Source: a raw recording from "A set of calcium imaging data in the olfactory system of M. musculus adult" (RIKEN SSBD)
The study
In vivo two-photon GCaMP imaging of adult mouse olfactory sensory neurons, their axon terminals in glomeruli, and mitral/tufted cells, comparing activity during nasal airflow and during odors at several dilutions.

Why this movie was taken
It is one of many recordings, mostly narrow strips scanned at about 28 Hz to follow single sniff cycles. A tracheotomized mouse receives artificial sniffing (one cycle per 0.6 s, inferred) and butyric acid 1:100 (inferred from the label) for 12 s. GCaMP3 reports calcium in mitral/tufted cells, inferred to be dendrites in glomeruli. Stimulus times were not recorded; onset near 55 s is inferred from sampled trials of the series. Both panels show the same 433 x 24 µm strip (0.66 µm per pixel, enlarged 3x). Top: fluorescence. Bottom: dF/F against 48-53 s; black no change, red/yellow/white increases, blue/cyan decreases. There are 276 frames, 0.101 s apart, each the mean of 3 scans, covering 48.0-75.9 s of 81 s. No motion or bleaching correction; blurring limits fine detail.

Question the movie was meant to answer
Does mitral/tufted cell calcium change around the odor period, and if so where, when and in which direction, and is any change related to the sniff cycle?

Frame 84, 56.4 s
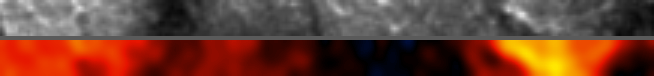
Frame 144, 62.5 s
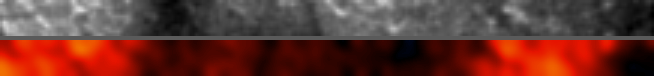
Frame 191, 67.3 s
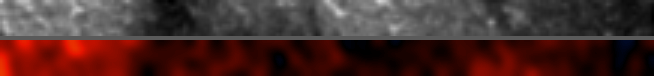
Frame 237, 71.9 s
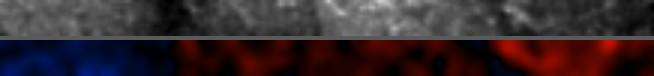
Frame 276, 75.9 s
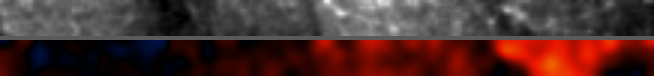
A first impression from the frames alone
Seconds-long calcium undershoot with near loss of the airflow rhythm after odor. Seen: calcium falls below its pre-odor level from about 67.8 s, is uniformly low by 68.7 s, stays about 5-6% down to 71.9 s and approaches reference only near 75-76 s. The pre-odor ripple is almost absent while the bright patch still follows the sniff. Inference: losing both baseline and rhythm suggests that airflow-driven input is blocked (adapted sensory axons, presynaptic inhibition) or that tufts are hyperpolarized. It also implies that the pre-odor baseline contained ongoing activity that could be removed.

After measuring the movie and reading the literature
After odor, one glomerulus briefly loses sniff rhythm
In 4 of 4 recordings of one glomerulus in one mouse, calcium fell below its earlier resting level when a 12-second smell ended and almost stopped following the sniff for about three seconds, while two neighbouring glomeruli kept the rhythm; the rhythm then returned before the resting level did.

Tests that could not be run come first: no no-odor trial, sensory-axon movie or drug condition was available, and all four movies show one glomerulus, odor and dilution. The cause is therefore untested.

In this tracheotomized mouse, air is drawn through the nose every 0.6 s (period measured), and before odor the left-hand glomerulus already ripples with it. After butyric acid ends, in 4 of 4 movies, it falls 8-12% below its earlier level in the gray panel (5-7% in the color panel), and the ripple drops from 3.4-3.8% to 0.15-1.08%. In two of four movies the remainder still exceeds noise, so the rhythm is nearly, not wholly, lost. An artificial 3.6% ripple added to the quiet period is detected.

Two neighbours in the same frames keep or exceed their pre-odor ripple, 4 of 4, so airflow, laser and detector were working. Displacement is about 0.2 um or less. A 10% gain loss cannot remove 69-96% of a ripple. Averaging three scans attenuates a 1.67 Hz ripple by only 5%, equally before and after odor, and the gray panel has no baseline division. Display offset changes the percent depth but not the ripple fractions. The excerpt stops before level has fully recovered.

The reader's timing needs correction. Rhythm and level separate: at 73.6-76 s ripple is back to 68-109% of its pre-odor size, but only 36-50% of the lost level has returned, 4 of 4. Brief once-per-sniff pulses of the measured size would hold up 6-8% of fluorescence, against 8-11% lost. Losing airflow-locked calcium could thus explain most of the fall, with a slower component left over. That estimate assumes a linear indicator, which GCaMP3 is not.

So removable, sniff-locked baseline activity is supported; blocked input is not shown. Adapted sensory neurons, presynaptic inhibition and silenced tufts all predict these signals. I lean weakly to the periphery, because prolonged-odor habituation was localised distal to the nerve terminals (PMC4585128). The far-right glomerulus speaks against a simple rule: in 4 of 4 it dipped for about a second, then rebounded with 2.4-3.4 times its ripple. I earlier called it more strongly activated; that holds as percent, not as absolute fluorescence.

The nearest paper opened, PMC13066794, already reports post-odor suppression of activated mitral/tufted glomeruli. What remains is the separate loss and earlier return of the airflow rhythm. The probable source (Iwata et al. 2017) could not be opened and may show it.

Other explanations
(a) Presynaptic GABA-B/D2 inhibition of sensory terminals, about 20%: fits specificity and seconds-long duration; untested. (b) Postsynaptic: spike adaptation, afterhyperpolarization or lasting local inhibition with input intact, about 25%: equally abolishes both signals. Supralinear GCaMP3 (established) could hide a small persisting ripple at the trough; but a pure threshold effect would predict ripple recovering with or after level, and it leads in 4/4. (c) Multiplicative artefact (bleaching, absorption, pH, focus), <5% as full cause: a 10% gain loss cannot remove 69-96% of ripple, neighbours rise, the signal recovers, and baseline does not fall with file number (0.287, 0.287, 0.301, 0.304). Slow pH quenching could still supply the late level deficit. (d) Airflow or pump failure: excluded by G2/G3 ripple. (e) Residual odor acting as an inhibitory ligand, <10%: not excluded. Percentages across sites are judgments, not measurements.

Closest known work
Nearest: PMC13066794 (opened by passages): GCaMP6f in mouse mitral/tufted glomerular dendrites; ON-responding glomeruli are suppressed after 5 s odors, OFF patterns persist for seconds or longer. Same: post-odor suppression of an activated glomerulus. Different: awake, passive odors, population correlations. Left as new, in the passages read: loss of the sniff-locked ripple and its earlier recovery than level. PMC8059884 (opened by passages): mitral/tufted suppression often accompanies glutamate below baseline; lists sensory adaptation, receptor inhibition or loss of external-tufted drive; responses during odor. PMC4585128 (opened by passages): after a 30 s odor, habituation is distal to olfactory nerve terminals; odor responses, not airflow rhythm. PMC13116878 (opened by passages): basal glomerular activity depends on airflow and sensory spiking. PMC7378796, PMC6597857, opened by passages: sniff-locked signals without odor; suppression visible only with sufficient ongoing activity. PMC3610170, PMC5719977, opened by passages: no matching undershoot found.

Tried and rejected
Bleaching, drift, contrast loss, repeated frames, saturation. Airflow failure. Ripple hidden by phase change: the fit is phase-free and still low. Fit too insensitive: injected 3.6% ripple is recovered; an injected 1% ripple gives 0.29-1.67%, so ripples near 1% are not reliably measured. Ripple and level recovering in one fixed proportion: rejected 4/4. Strong activation alone as cause: not testable, since G1 and G4 rank differently by percent and absolute response. Undershoot scaling with odor response inside the patch: weak, r -0.16 to -0.49 within columns 0-120, not used. A last search on sensory-neuron inhibition was not run (quota).

